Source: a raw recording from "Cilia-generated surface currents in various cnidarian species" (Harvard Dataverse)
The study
Live cnidarians of many groups (corals, anemones, corallimorpharians, zoanthids, octocorals, hydrozoans, scyphozoans, cubozoans, a staurozoan) were filmed after a concentrated suspension of fluorescent beads was applied, to trace any water movement along the body surface. There are usually three specimens or colonies per species; no treatments or controls are recorded.

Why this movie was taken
It is one of three Eudendrium specimens, a hydroid with tentacled polyps on stalks, given 1-5 µm beads; when is not recorded. It is a magnified colour-camera video under red fluorescence lighting. Beads are bright dots, clumps or clouds, and discs when out of focus; glow enlarges them. Tints depend on lighting; no tissue stain is recorded and cilia are not labelled. The round black border is the edge of the optics. Orientation and µm/pixel are unknown. The excerpt, chosen for a steady view, has 300 frames 0.0667 s apart, 12.0 to 32.0 s of a 109 s video; one frame in 2 kept, shrunk 2.25x, dark margins cropped. Beads can also move by sinking, leftover flow or animal movement, and can stick in mucus; whole-view shifts and focus or brightness changes can come from the camera or operator.

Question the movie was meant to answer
Do beads near the animal's surface move, and if so where, in what direction and how steadily?

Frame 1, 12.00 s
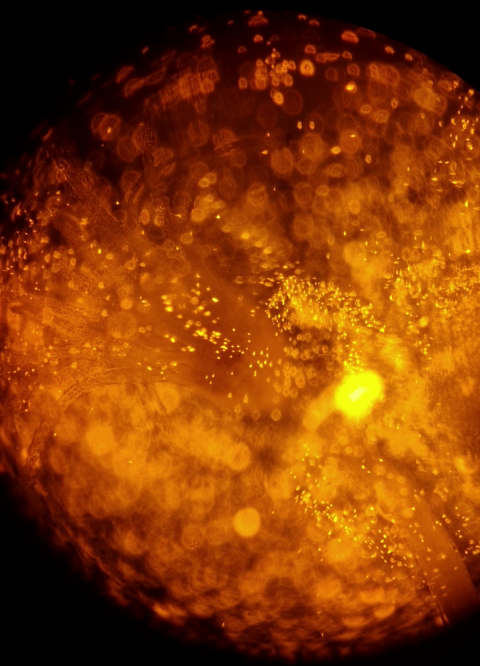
Eudendrium is a colonial hydroid. Each polyp sits on a stalk sheathed in chitinous perisarc and carries one whorl of solid, thread-like tentacles around a flared hypostome that bears the mouth. Two epithelia separated by mesoglea build the body: an outer epidermis of contractile epitheliomuscular cells and stinging cells, and a gastrodermis, which in hydrozoans typically has flagella that stir the gut fluid. Prey is caught mainly by tentacles and nematocysts, so the polyp need not drive water over its outside. Whether its epidermis does so is what the beads test: beating cilia should carry near-surface beads steadily along consistent paths, whereas a surface without them should leave beads stuck, sinking, drifting or moved only by muscle.

At this moment the polyp is surrounded by bead suspension. Sharp beads lie in patches over a smooth, darker central region, probably body wall or stalk close to the focal plane, while rings and haze mark beads at other depths. Faint striations fan out to one side, perhaps tentacles or folded tissue, and a straight-edged band at the opposite lower margin may be a stalk. The brilliant mass beside the central patch is probably clumped beads, possibly bound in mucus. A single frame cannot show whether any of them are moving.

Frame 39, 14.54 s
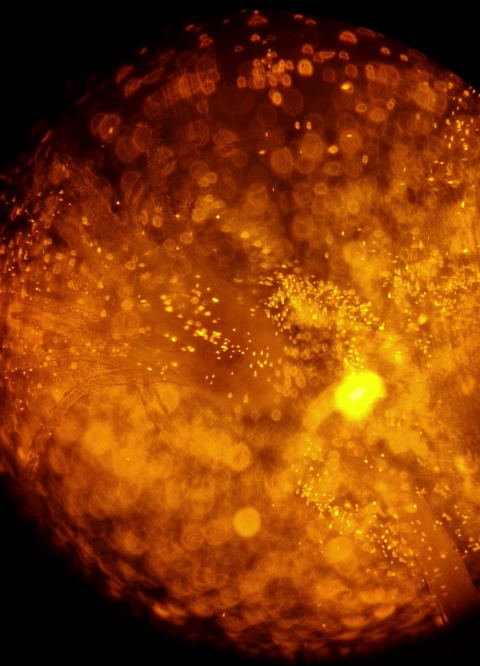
Water is moving past the polyp, but the body surface does not carry beads with it. Over these 2.5 s the sharp beads on the smooth central region and the brilliant clump stay put, so they are probably stuck to epidermis or mucus, or resting.

The fastest movement is beside the animal. A band of sharp beads between the clump and the presumed stalk travels about one and a half bead-widths, obliquely upward past the base of the body. The dense patch beside the central region is not fixed either: its beads shift the same general way, by a fraction of a bead-width near the body and more on its outer side. Farther above, sharp and defocused beads drift toward the striated fan, and those near the field's far edge go about one bead-width.

Beads thus move more the farther they lie from the still surface. Water flowing past a body that holds it still at its surface would do this, whereas cilia would normally drive the nearest beads hardest. Bead depth is unknown, so this stays an inference. The body and presumed tentacles make no abrupt contraction.

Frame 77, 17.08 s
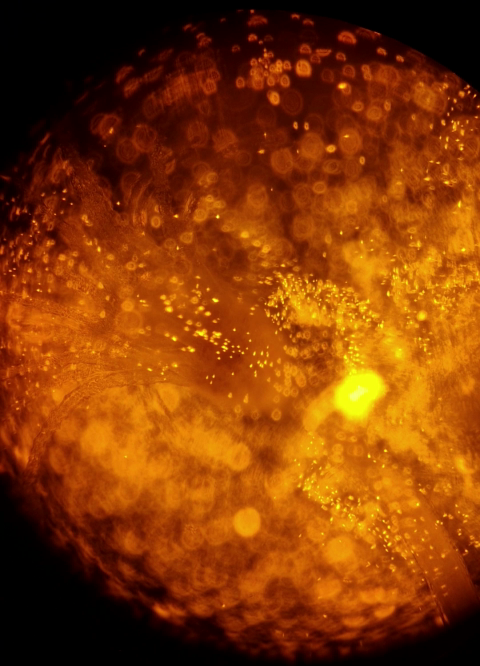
The flow past the polyp continues at nearly the same pace, while its central surface still holds its beads and the clump in place after about 5 s. The bead band between the clump and the presumed stalk advances another one and a half bead-widths or so. The dense patch keeps shearing: its outer beads creep upward two to three times as fast as those next to the body. Above, beads out to the field's far edge drift toward the fan at up to about one bead-width, without an evident pulse. Together these paths run up past the base of the body and then turn toward the fan, as expected of water passing around an obstacle.

The fan itself is also moving. The tentacle-like process at its upper margin becomes better defined and tilts by about two bead-widths, back toward the body. Drifting beads farther out go the opposite way, so that drift does not simply push it over. Slow contraction of epitheliomuscular cells along one side of a tentacle would bend it like this, though local eddies or passive recoil remain possible. Steady drift alone does not establish ciliary beating.

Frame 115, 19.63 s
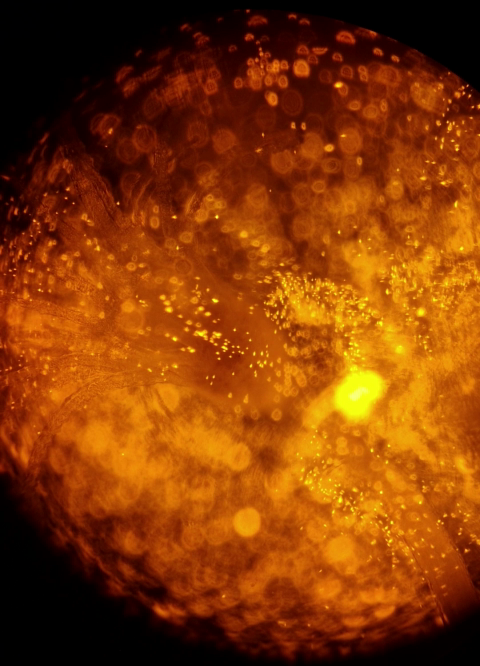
The polyp's central epidermis still shows no bead transport after about 7.6 s, while water streams by at an almost even rate. Beads between the clump and the presumed stalk move on by about one and a half bead-widths, the outer dense patch by well under one, and the central beads not at all. This gradient continues to favour an outside current, slowed near the body, over a fast surface current made by it.

Above the patch, drift toward the fan goes on but is unequal. Sharp beads and those near the far edge move, whereas several large defocused rings hardly do, so beads at different depths are in water moving at different speeds. Residual flow could supply this, and a weak distant ciliary current cannot be excluded.

The presumed tentacle at the fan's upper margin keeps tilting slowly toward the body, against the drift farther out, and its striations become clearer. Beads on the body and the stalk edges stay equally sharp, so this is tentacle movement and not refocusing. It is gradual, with no abrupt withdrawal, and slow epitheliomuscular bending is the likeliest cause.

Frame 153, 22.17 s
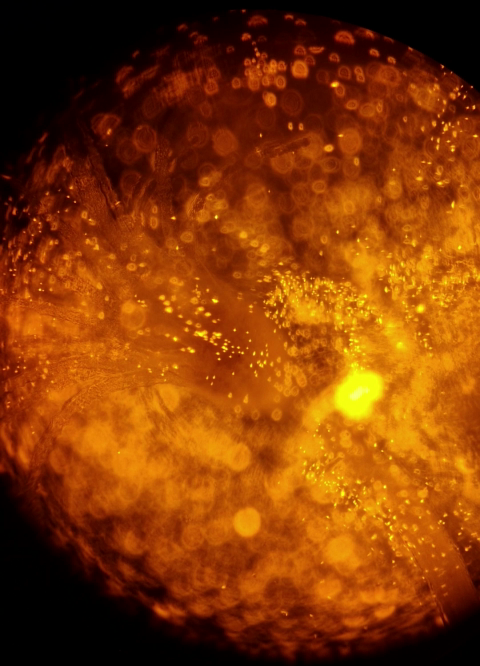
The polyp is slowly rearranging its tentacles while beads stay fixed on its body. A presumed tentacle of the upper fan now stands out as a slim process and has swung about three more bead-widths toward the body, pivoting near its base. Beyond the central patch, a vague dark texture resolves into a granular, dark-edged rod, probably a segment of another tentacle. Beads nearby and on the body keep their focus, so the rod itself is changing depth. Neither movement follows the bead drift above the body, which runs the other way, so gradual epitheliomuscular bending is more likely than passive carriage. In hydrozoan tentacles, the fine texture can come from stacked endodermal cells or nematocysts.

Beads over the central epidermis remain fixed after about 10 s, with no sign of surface transport. The stream between the clump and the presumed stalk again advances about one and a half bead-widths, and the outer dense patch follows more slowly. Above, beads creep about one bead-width at most toward the fan while many large rings hardly move. The steady, unequal drift suits layered flow around the polyp better than the polyp moving as a whole.

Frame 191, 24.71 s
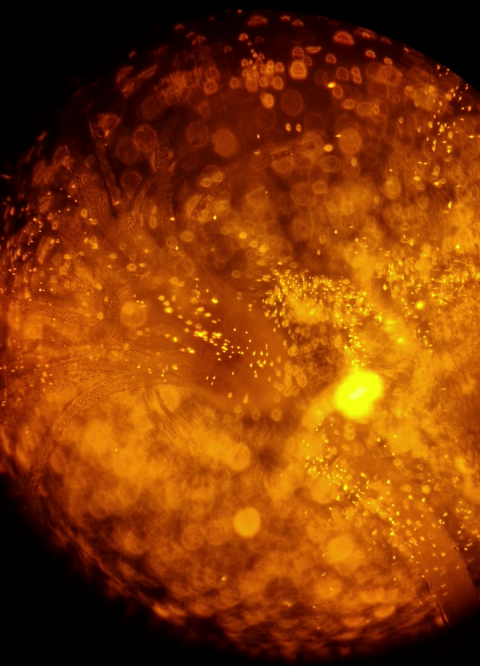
Two presumed tentacles continue to bend. In the upper fan, a long two-edged process pivots near its base and its shaft swings another two bead-widths toward the body. Beyond the central patch, the rod loses its dark outline and its far end slides about two bead-widths away from the fan, toward a bright bead that barely moves. A row of fine dots appears along one edge, either nematocysts in the epidermis or small beads stuck to it. Neighbouring beads keep their focus, so the tentacle is moving through depth as well as sideways. Both tentacles move against the water drift above the body, which makes slow epitheliomuscular contraction likelier than passive sway, although no abrupt shortening is visible.

Beads over the central epidermis hold their pattern after nearly 13 s. The stream past the clump still advances by more than a bead-width and the outer dense patch by less, while the sharp pair and the beads near the far edge drift up to about one bead-width toward the fan. That persistently slow, unequal motion suits a residual current around the polyp better than pumping by its surface.

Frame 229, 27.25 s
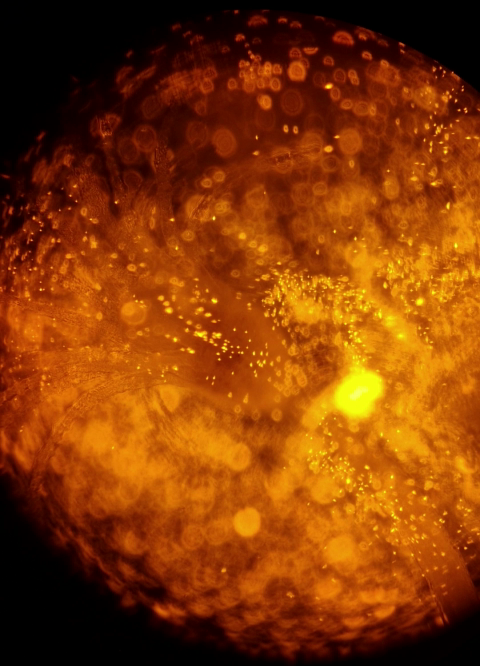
Tentacle bending continues over a wider area. The upper fan process keeps swinging toward the body, by one to two bead-widths more, while its tip gains granular detail and its shaft loses some of its dark outline. A faint shaft now runs from the fan side to the rod, which supports reading the rod as the outer part of a tentacle held back over the body. Its dots spread along its length; they are probably nematocysts or stacked endodermal cells, with adhering beads also possible. Beads stuck to the body and the edges of the presumed stalk stay about as sharp as before, so the tentacles are changing depth and the view is not being refocused. Slow epitheliomuscular activity is the likeliest cause.

The central epidermis still carries its beads in a fixed pattern after about 15 s, so they are probably attached or resting. Water nearby keeps moving: the stream below the clump advances more than a bead-width, and far below the polyp other small beads rise toward the body. The sharp pair above creeps toward the fan again, while large rings and the bead at the rod's end barely move. None of this requires ciliary beating.

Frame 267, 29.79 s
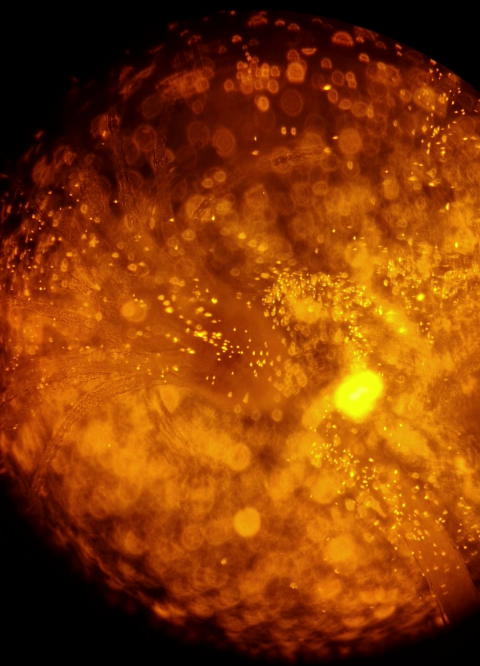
The polyp's central epidermis still carries no beads along after nearly 18 s: the sharp beads there and the brilliant clump keep their places, so attachment or simple resting remains the best reading. The dense patch beside them is not fixed; its outer beads creep almost a bead-width upward in this interval, and its inner beads less than half as far.

The water beyond is moving as one broad curve. Far below the polyp, small spots rise toward the body by about two bead-widths. Between the clump and the presumed stalk, beads advance nearly as far, slightly faster than at the start. Above the body, the sharp pair and its neighbours drift half to one bead-width toward the fan, and the beads near the far edge have slowed. Large rings hardly move. Weak circulation around the polyp explains this better than a current generated at its still surface.

The upper fan tentacle continues its slow swing toward the body, with granular detail along its shaft, and the rod becomes a paler, looped outline reaching the bright bead. Gentle tentacle bending through the focal plane fits both, without abrupt contraction.

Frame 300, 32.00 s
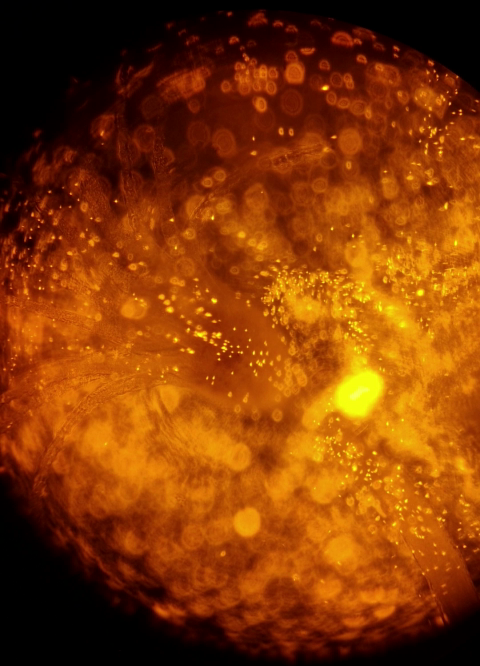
The polyp ends the excerpt with no visible transport over its central epidermis: after 20 s the sharp beads there and the brilliant clump hold their pattern, the beads to within a fraction of their own width. Known ciliary surface currents would normally displace beads clearly in that time, so this patch probably lacks an effective one, although mucus-bound beads could hide flow just above it.

Water elsewhere still circulates. The stream between the clump and the presumed stalk moves another one and a half bead-widths, and has carried its fastest beads about a clump's width in all. The dense patch has sheared, its outer side several bead-widths up from where it began and its body side much less. Above, the sharp pair creeps toward the fan, while the bead at the rod's end and the large rings scarcely move; spots far below advance again toward the body. Distant cilia are not excluded.

The upper fan tentacle has swung farther still and now stands roughly upright, having crossed a gap of about ten bead-widths since 17 s against the bead drift above the body. Slow active bending is the best explanation, with no abrupt contraction.

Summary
Eudendrium polyps catch prey mainly with tentacles and nematocysts, so they need not pump water over themselves. From 12.00 to 32.00 s, beads on the smooth central body surface moved by only a fraction of their width, and the brilliant clump stayed in place. They were probably stuck to epidermis or mucus, or resting there.

Water around this surface moved throughout. The fastest beads, between the clump and the presumed stalk, travelled about a clump's width, or roughly twelve bead-widths, in 20 s. The dense patch beside the body sheared: its outer side crept up about six bead-widths and the rest two or three. Above the body, beads drifted four to seven bead-widths toward the striated fan, and below it spots rose toward the body.

The presumed tentacles moved too. One in the upper fan swung about ten bead-widths toward the body between about 17 and 32 s, and a rod, probably the end of another, came into focus from about 19 s and slid away from the fan. Beads on the body and the stalk edges stayed about equally sharp, so this was slow bending and not focus drift. No abrupt contraction was visible.

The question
The movie answers this partly. Beads on the central epidermis do not visibly move, so no effective surface current shows there, although mucus could hold beads beneath moving water.

Beads elsewhere move slowly and steadily, without an obvious pulse: toward the body below it, obliquely upward between the clump and stalk, then toward the fan above the body. The stream beside the stalk runs at a little over half a bead-width per second and quickens slightly, while beads near the far edge slow to about half their first speed. Many large rings hardly move, so drift differs with depth or place. Speed rises from almost nothing on the body, through the dense patch, to the stream outside. Outside water slowed by a still surface would give this gradient, whereas cilia should normally move the nearest beads fastest. Residual circulation is therefore the likeliest cause. Weak or distant cilia are not excluded, since bead depth, speed in real units and a bead-only control are missing. Another Eudendrium specimen shows the same split, with beads held on the polyp and stalk while free beads drift past.

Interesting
1. The drift below, beside and above the polyp forms one slow curve around it. This could be leftover flow, lamp-driven convection or, less likely, ciliary flow. I am fairly sure of the pattern but not of its cause. Tracking beads at several depths, with the lamp dimmed and with an empty or immobilised polyp, would test it.

2. Beads stay fixed on the central surface while others pass nearby. A sticky coat could hold them, perhaps aiding capture or defence; in Hydra, the ectoderm bears a fibrous cuticle with glycoproteins and glycosaminoglycans (PMC3531485). I am sure they stay, but unsure why. Gentle rinsing, mucus staining and electron microscopy for cilia would separate adhesion from resting.

3. The upper fan tentacle swings against the bead drift above the body, so the polyp is probably bending it with epitheliomuscular cells, perhaps opening its crown. I am sure of the movement and moderately sure it is active. Filming before and after a muscle relaxant, in still water, would test it. The granules and dots on this tentacle and the rod could be nematocysts, endodermal cells or adhering beads; a nematocyst stain would tell.

